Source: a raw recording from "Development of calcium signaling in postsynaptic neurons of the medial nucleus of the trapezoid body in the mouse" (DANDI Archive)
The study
The MNTB is an auditory brainstem relay of glycinergic neurons, each driven by a giant glutamatergic synapse, the calyx of Held. The authors image calcium in MNTB neurons in brainstem slices from mice aged one day to three weeks, spanning hearing onset at about day 12, while giving receptor agonists or trains of electrical stimuli.

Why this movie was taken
It is one of many recordings made to compare calcium signalling through different transmitter receptors across ages; it was not picked for what it shows and may be uneventful. Here AMPA, an agonist of AMPA-type glutamate receptors, is applied to a slice from a female mouse at postnatal day 13. Widefield GCaMP fluorescence (brighter when calcium rises). Left: fluorescence, uncorrected. Right: dF/F against the first 40 s, roughly corrected for bleaching (dark grey none, black -7.3%, white +21.8%). Motion is not corrected: paired light and dark edges suggest movement, slowly darkening cells may be bleaching, and bands or uniform shifts may be optical. 100 frames, every second raw frame, about 6 s apart, 0 to 595.1 s; pixels binned 4x4. Drug time and dose and the spatial scale are not recorded; the view may be rotated or mirrored.

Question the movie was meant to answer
Does calcium change in MNTB cells at this age when AMPA is applied, and if so when, in which cells and for how long?

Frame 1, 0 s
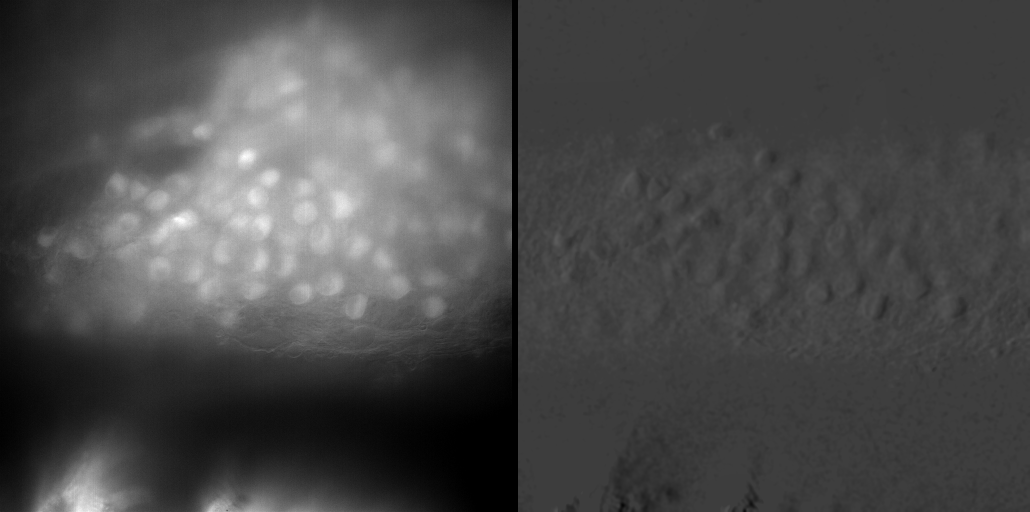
The cells here are principal neurons of the MNTB, packed as rounded bodies 13 days after birth, about a day past hearing onset. In the intact brainstem, a globular bushy cell from the opposite cochlear nucleus wraps each one in a calyx of Held. Glutamate from the calyx opens AMPA receptors, the neuron fires almost one-for-one, and it releases glycine onto its targets, turning excitation into precisely timed inhibition.

Applied AMPA bypasses the calyx and acts directly on these receptors. Calcium could then enter through receptors lacking GluA2, or through voltage-gated channels opened by depolarization, with possible release from stores; pumps, exchangers and buffers would bring it back down. From other work, AMPA receptors shift toward fast GluA4-rich forms around this age, and potassium channels limit depolarization, so the response may be smaller or briefer than in neonates. AMPA also desensitizes its receptors.

For now the neurons appear to be at rest: dF/F is nearly flat, and no cell body fills with a calcium rise. The paired light and dark rims reflect slight tissue movement. Somata differ in raw GCaMP brightness, but that probably mixes expression, depth and focus with resting calcium, so it does not identify active cells.

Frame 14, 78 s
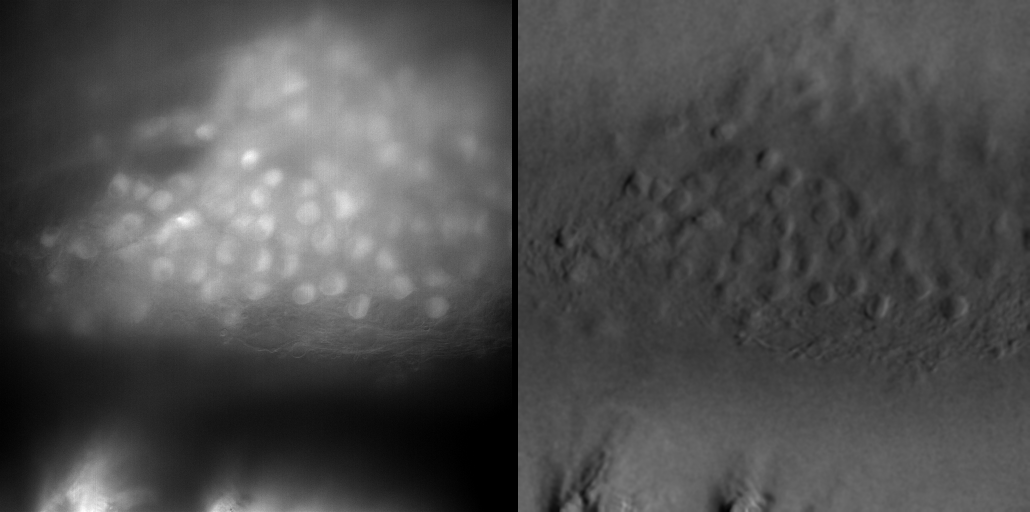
The MNTB neurons show no sign of a calcium response over these 78 s, so either AMPA has not reached them yet or their response is too small to see here. A real rise should fill a soma with signal, probably within seconds of agonist binding. Instead, each cell body gains a dark rim on one side and a bright rim on the other, and these deepen gradually from about 36 s as the whole slice creeps in one direction. The fibres along the edge of the nucleus show the same pairing.

A few sharply focused somata also look slightly dark inside, which drift, a small focus change or bleaching explains more easily than calcium falling below rest. The broad brightening that comes and goes extends into areas without resolved neurons, so it is probably optical.

The neurons also show no clear spontaneous transients. That fits a slice in which the calyces have lost their drive from the cochlea, although frames 6 s apart could miss brief spiking.

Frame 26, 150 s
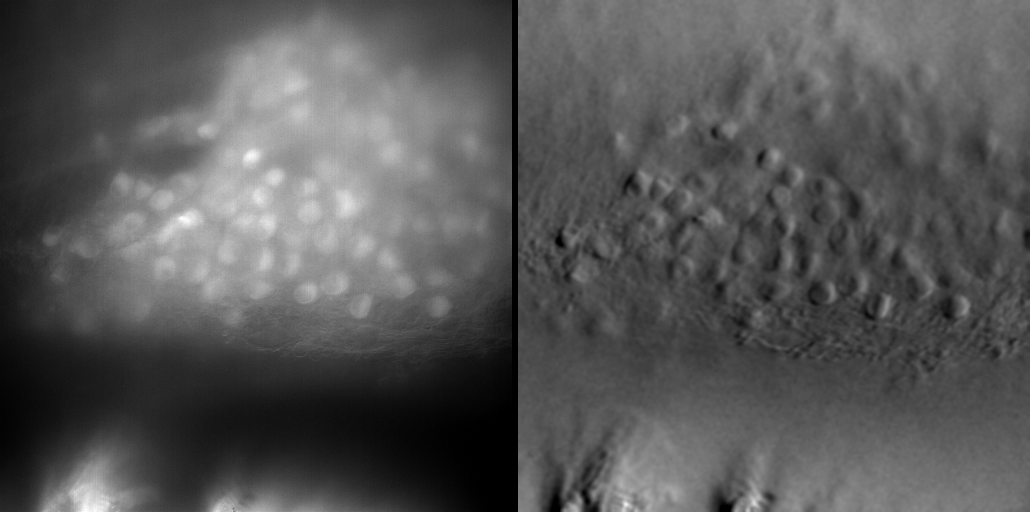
The MNTB neurons still show no convincing calcium response up to 150 s. Their somata stay close to the dF/F of the surrounding tissue until 138 s. At 150 s contrast jumps across the whole nucleus, but each cell mainly deepens its existing dark and bright rims. The fibres below and the tissue at the slice margin sharpen the same way, and the somata have shifted slightly in the direction of the earlier creep. So the slice has moved faster in this last step, perhaps as the bath flow changed or the tissue began to swell; the movie cannot tell which.

A few blurred, deeper neurons and some at the edge of the cell group look slightly brighter inside at 150 s. This could be the first calcium entry as AMPA depolarizes them, but displacement or refocusing could look the same. If AMPA is arriving, these somata should fill further and rise above the neighbouring tissue in the next frames.

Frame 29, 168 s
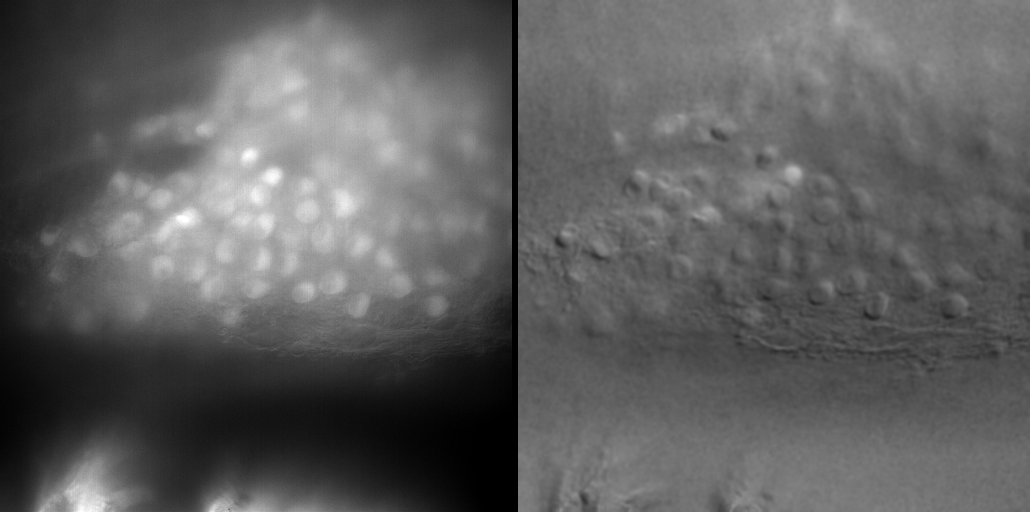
The first MNTB neurons are now clearly raising calcium. Blurred cells at the edge of the nucleus, whose hint of brightening at 150 s could have been displacement, are distinctly brighter from 156 s and stay so while the slice slides back, so that rise was probably real. At 168 s a sharply focused soma near the upper edge of the group follows: at 162 s it had only a paired rim, and within one 6 s step its whole cell body brightens by about 10% in GCaMP fluorescence. A diffuse glow beside it probably comes from deeper neurons or neuropil that are also rising.

Motion is an unlikely cause, because the rims are fading across the nucleus and the same cells stand out when the sliding is allowed for.

AMPA may be arriving, with depolarization opening voltage-gated calcium channels, and calcium perhaps also passing through the AMPA receptors themselves, in the most accessible or excitable cells first. Many neighbours are still close to baseline, so spread to other somata would favour the drug over chance activity in a few cells.

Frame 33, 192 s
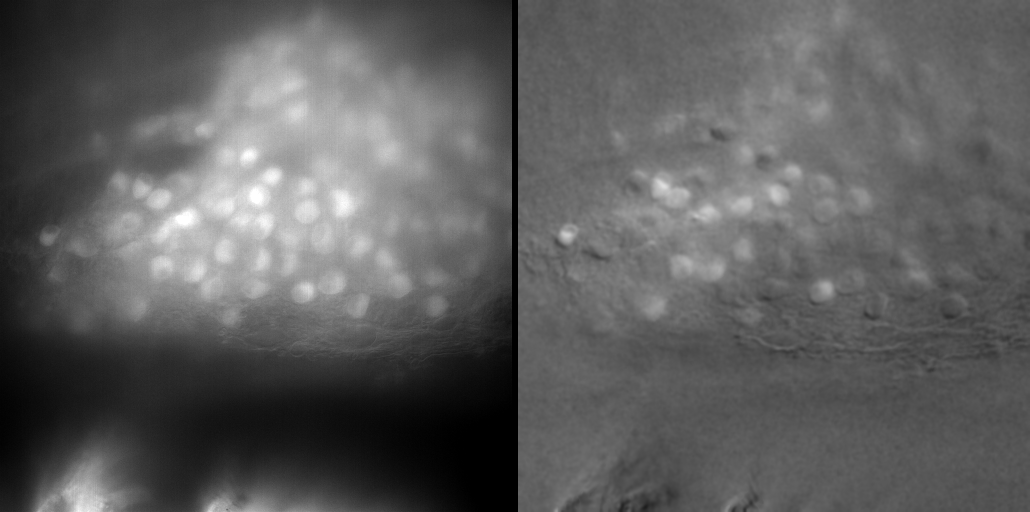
The MNTB neurons are now responding as a population: from 168 to 192 s the calcium rise spreads from a handful of cells to about twenty somata that are more than 6% brighter than at the start, which makes AMPA arrival much more likely than isolated spontaneous events. An adjacent neuron fills by 174 s, and one near the fibre border follows. A close pair toward the tapered end of the nucleus, and a cell at its tip, become bright mainly at 180 to 192 s. Whole somata brighten while the slice stays fairly still, so this is calcium rather than displacement.

Recruitment is staggered but quick, most responders passing half of their rise by about 180 s, and it follows no clean wavefront across the responding group. Each cell probably crosses its threshold for calcium entry at its own time, set by drug access, receptor density and potassium conductance; many neurons on the opposite side remain weak or flat.

The first focused responder has already lost about a quarter of its peak by 192 s while others climb. Extrusion and buffering may be overtaking entry there as its AMPA receptors desensitize or its calcium channels inactivate.

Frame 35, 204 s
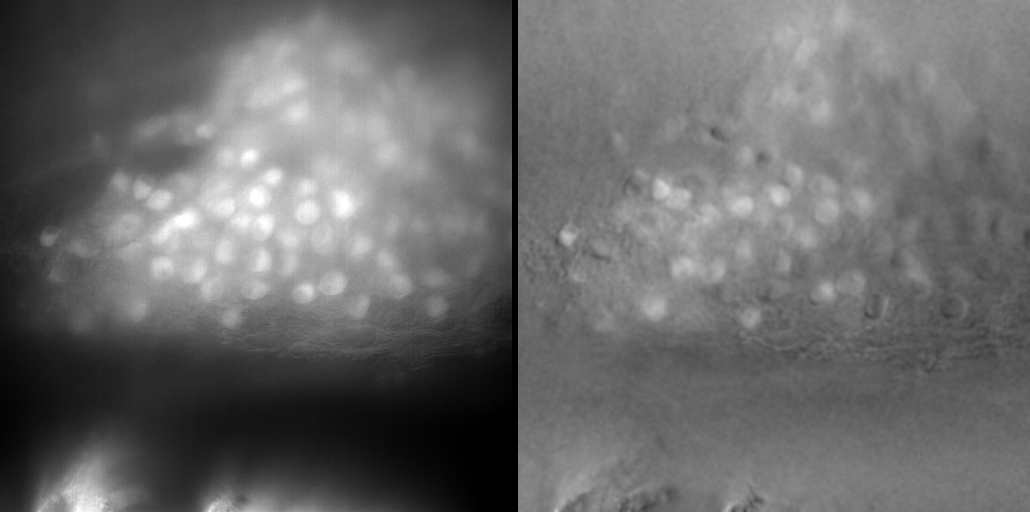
The calcium response reaches its brightest point so far, as later MNTB neurons join while almost all of the early ones stay up. Between 192 and 204 s a large soma in the middle of the nucleus fills clearly, along with dimmer neighbours and two cells near the fibre border. By 204 s about three quarters of the somata I can follow are more than 4% above their starting level, and the responders average about 10%. Blurred, probably deeper neurons at the far end of the nucleus rise too, perhaps because AMPA reaches them later.

The staggered starts have therefore merged into one sustained population response. The cell at the tip, one of the close pair and the early responder near the fibres level off or stand out slightly less, but they remain well filled, partly because the tissue around them is also brightening. Calcium entry is still matching or exceeding clearance in most cells.

Several neurons on the opposite side rise by only about 1%, although some of those near the fibres are in good focus. The background also brightens outside the nucleus, probably optically, so small gains there do not count as new responders.

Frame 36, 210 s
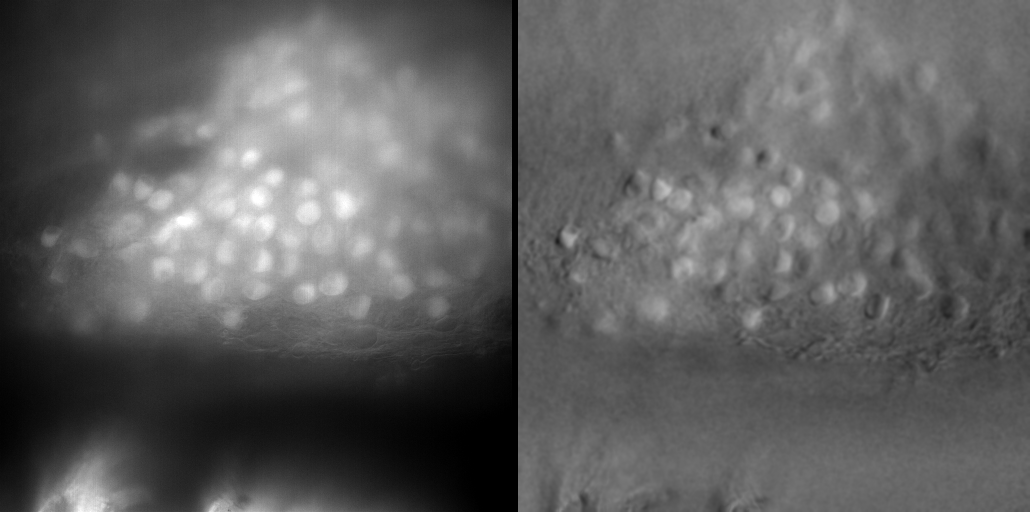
The MNTB neurons add no clear new responders in this interval, and most hold their calcium, so recruitment has at least paused near its peak. The whole field dims, but neurons on the silent side and tissue outside the nucleus lose as much as the responders do, so most of that drop is optical and not calcium being cleared.

A few early responders do slip against their own surroundings: the first focused soma, the close pair toward the tapered end and one large soma near the fibre border all stand out less, although the pair and the fibre-border soma remain filled. By contrast, the large soma in the middle of the nucleus and a neighbour hold, as do others near the fibres.

In the persistent cells, AMPA-driven depolarization is probably still sustaining calcium entry against extrusion. In the slipping ones, receptor desensitization, calcium-channel inactivation or stronger clearance may have begun to tip the balance.

The slice is sliding again, so half-bright somata and the sharper rim on the tip cell show displacement and do not mark a fall or a fresh entry of calcium.

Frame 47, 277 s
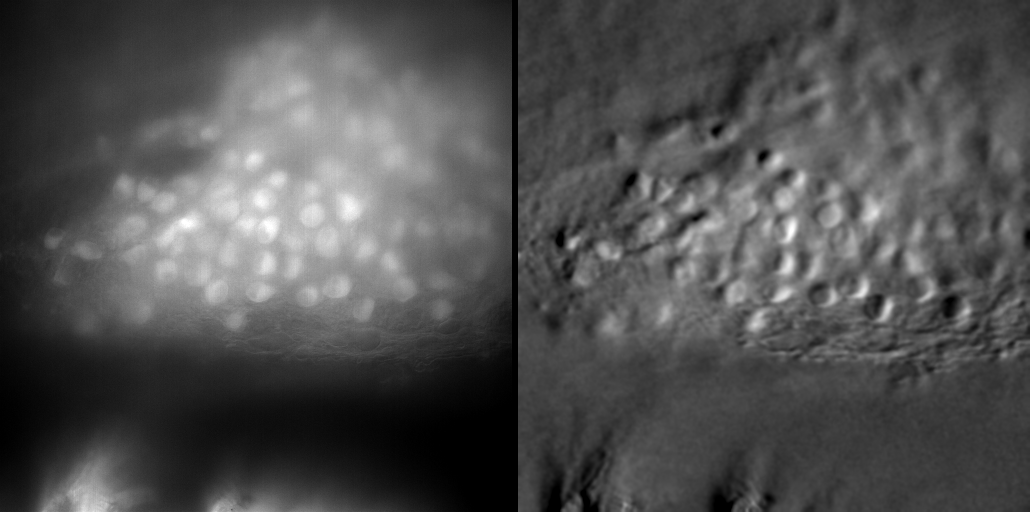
The MNTB population keeps its calcium raised on a plateau through 277 s. The apparent emptying of many somata comes mostly from the slice, which slides on by about 4 pixels to roughly a third of a soma diameter from its starting position, so each filled cell is split into a dark and a bright side. When each soma is followed as it moves, the responders remain about 6% above their starting level, while silent neurons on the opposite side fall about 3% below theirs; that gap of 7 to 8% barely changes.

Within the plateau the cells diverge. The tip cell, the first focused responder and the close pair toward the tapered end lose much of their rise by about 234 s. The large central soma and its neighbour stay well filled, and two cells in the middle keep climbing until about 240 to 264 s. Two somata near the fibres brighten late and slowly; they also come into sharper focus, so only part of that gain may be calcium.

A plateau of more than a minute means that calcium entry is keeping pace with pumps, exchangers and buffers. AMPA receptors that are only partly desensitized, or continued depolarization, could sustain it; without the dosing time these cannot be separated.

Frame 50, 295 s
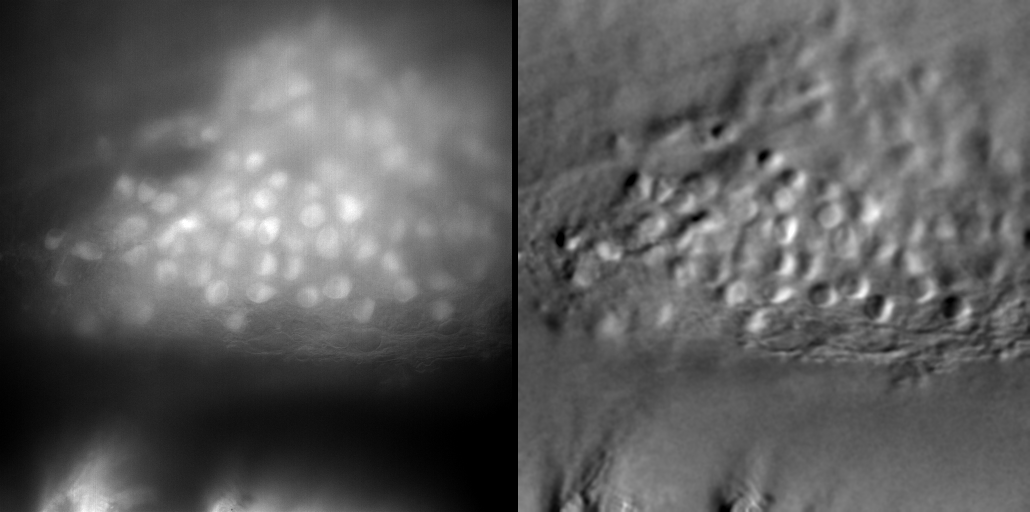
The MNTB neurons hold most of their raised calcium between 277 and 295 s, with only a slight fall and no new burst of recruitment. Followed as they move, the responders average about 5.5% above their starting level, compared with 6% at 277 s, while silent neurons on the opposite side do not change. The large central soma and its neighbour stay filled, and the somata near the fibres that brightened late are at or near their highest level. Because they are also in their sharpest focus, the last part of that gain may not be calcium.

The broad brightening reaches the cell-free area beyond the slice, so it is stray light returning after a brief dip at 277 s and does not report calcium entry.

The response has now lasted about two minutes. Leftover calcium alone would probably have been pumped out within that time, so a small sustained entry is likely, through AMPA receptors that still conduct or through channels held open by depolarization. The slice keeps creeping slowly, which deepens the rims and makes the fill look patchier than it is.

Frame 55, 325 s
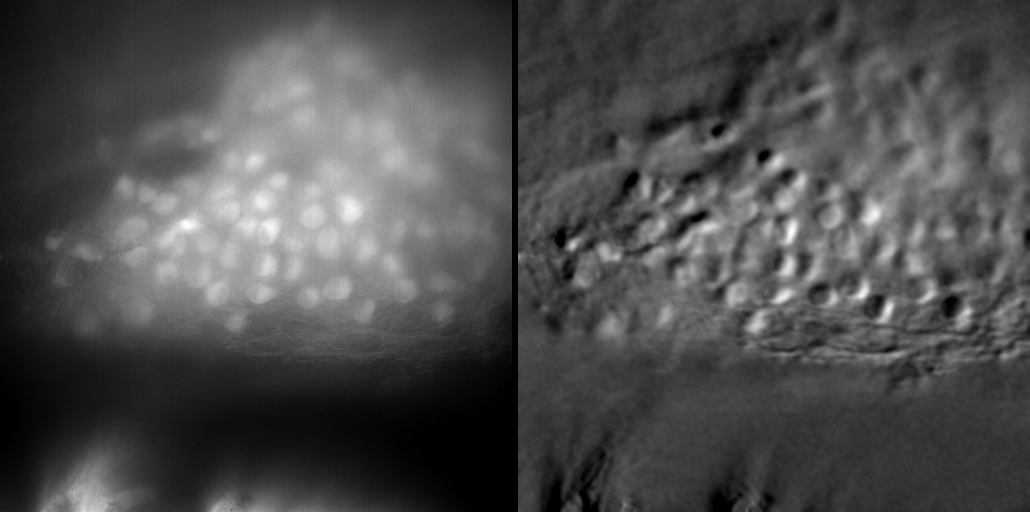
Calcium in the MNTB neurons begins a slow decline between 295 and 325 s. Followed as they move, the responders fall from about 5.5 to 3.7% above their starting level while silent neurons on the opposite side barely change, so the loss is specific to the cells that responded. The large central soma and its neighbour share in it, although they remain among the brighter cells. The bulk of the response has therefore lasted well over two minutes.

Such a gradual fall, shared by most responders, suggests a slow change in what drives them: AMPA may be washing out, receptors may be desensitizing further, or depolarization may be easing, so that pumps and exchangers gain on entry. The movie cannot tell these apart.

Between 319 and 325 s the whole field dims at once, including the cell-free area, so that step is stray light. The neurons stand out more at 325 s without any renewed response, and the slice is still creeping, so the rims continue to deepen and partly hide the decline.

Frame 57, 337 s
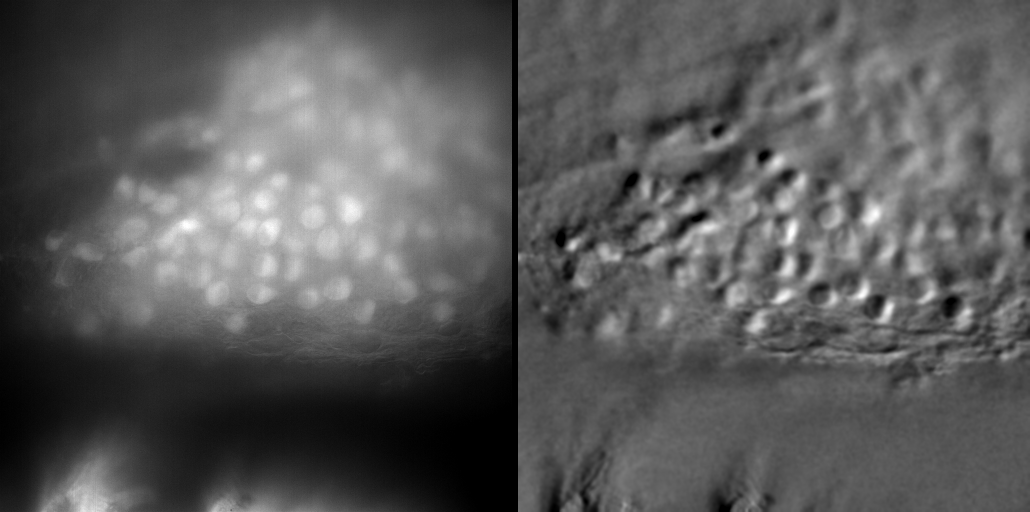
The MNTB neurons pause in their slow decline between 325 and 337 s: followed as they move, the responders stay about 3.5% above their starting level and keep the same margin over silent neurons on the opposite side. No soma fills or drops suddenly. The large central soma and its neighbour are still visibly raised, so the population has not yet returned to rest.

The dimming seen at 325 s reverses over these 12 s, most strongly in the cell-free area beyond the slice. That confirms it as an optical fluctuation, and neurons standing out slightly less from their surroundings now are not losing calcium.

Residual calcium entry nearly balanced by extrusion would produce this slow tail. Whether AMPA is still present is unknown: lingering drug acting on partly desensitized receptors, or slow recovery from depolarization after it has left, would look alike. The slice has crept further from its starting position, so the pattern of rims alone cannot be read as a stable calcium level.

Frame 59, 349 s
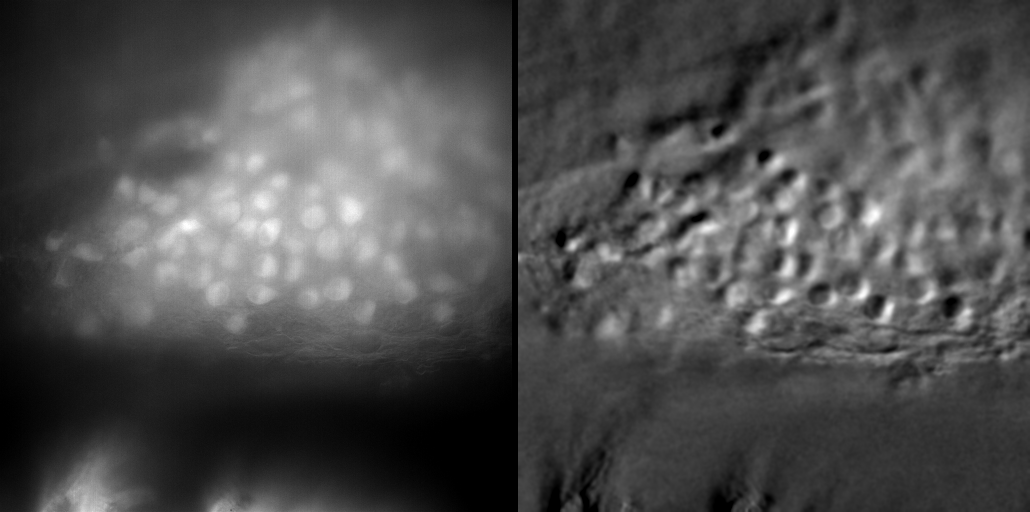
The MNTB neurons hold their remaining calcium between 337 and 349 s. Followed as they move, the responders stay about 3.5% above their starting level, with little change in their margin over silent neurons, and no soma fills or empties in a single step. The stray-light background dims again by 343 s, most strongly in the cell-free area beyond the slice, so that change reports neither calcium clearance nor a response.

About three minutes after the first cells rose, the population shows neither a second wave nor a rebound, only a slowly fading tail of the first episode. The large central soma and its neighbour belong to this tail, so their fill is partly calcium, although the growing displacement distorts its shape.

A small residual entry, through receptors that still conduct or through voltage-gated channels, probably keeps calcium above rest while pumps and exchangers work against it. Differences in bleaching between cells make its exact size uncertain.

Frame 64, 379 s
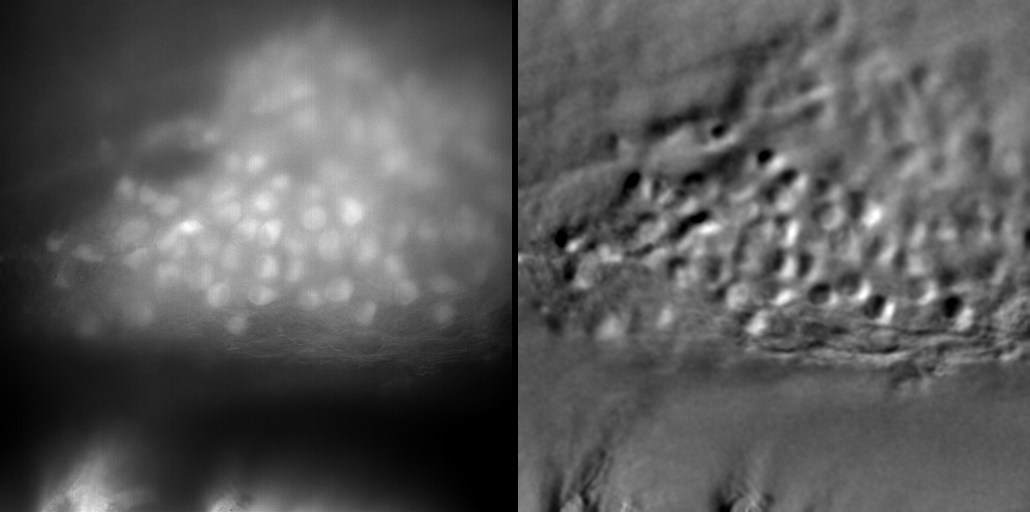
The MNTB neurons continue their slow decline from 349 to 379 s. Followed as they move, the responders fall from about 3.7 to 1.6% above their starting level; silent neurons on the opposite side lose about 1.4% over the same time, so part of the fall is bleaching or loss of focus and only the remainder can be calcium. No soma fills or recruits a neighbour.

The jump in dF/F at 379 s appears in a single step and is strongest in the cell-free area beyond the slice, so stray light has returned and the population has not been reactivated; a calcium response would have favoured the somata.

The large central soma and its neighbour fade with the rest, which fits cells shedding a shared calcium load better than a fixed optical offset. The slice has now crept almost half a soma diameter from where it began, so deep rims increasingly mask what remains. The visible response is still one long episode, decaying over minutes without a sign of delayed calcium overload.

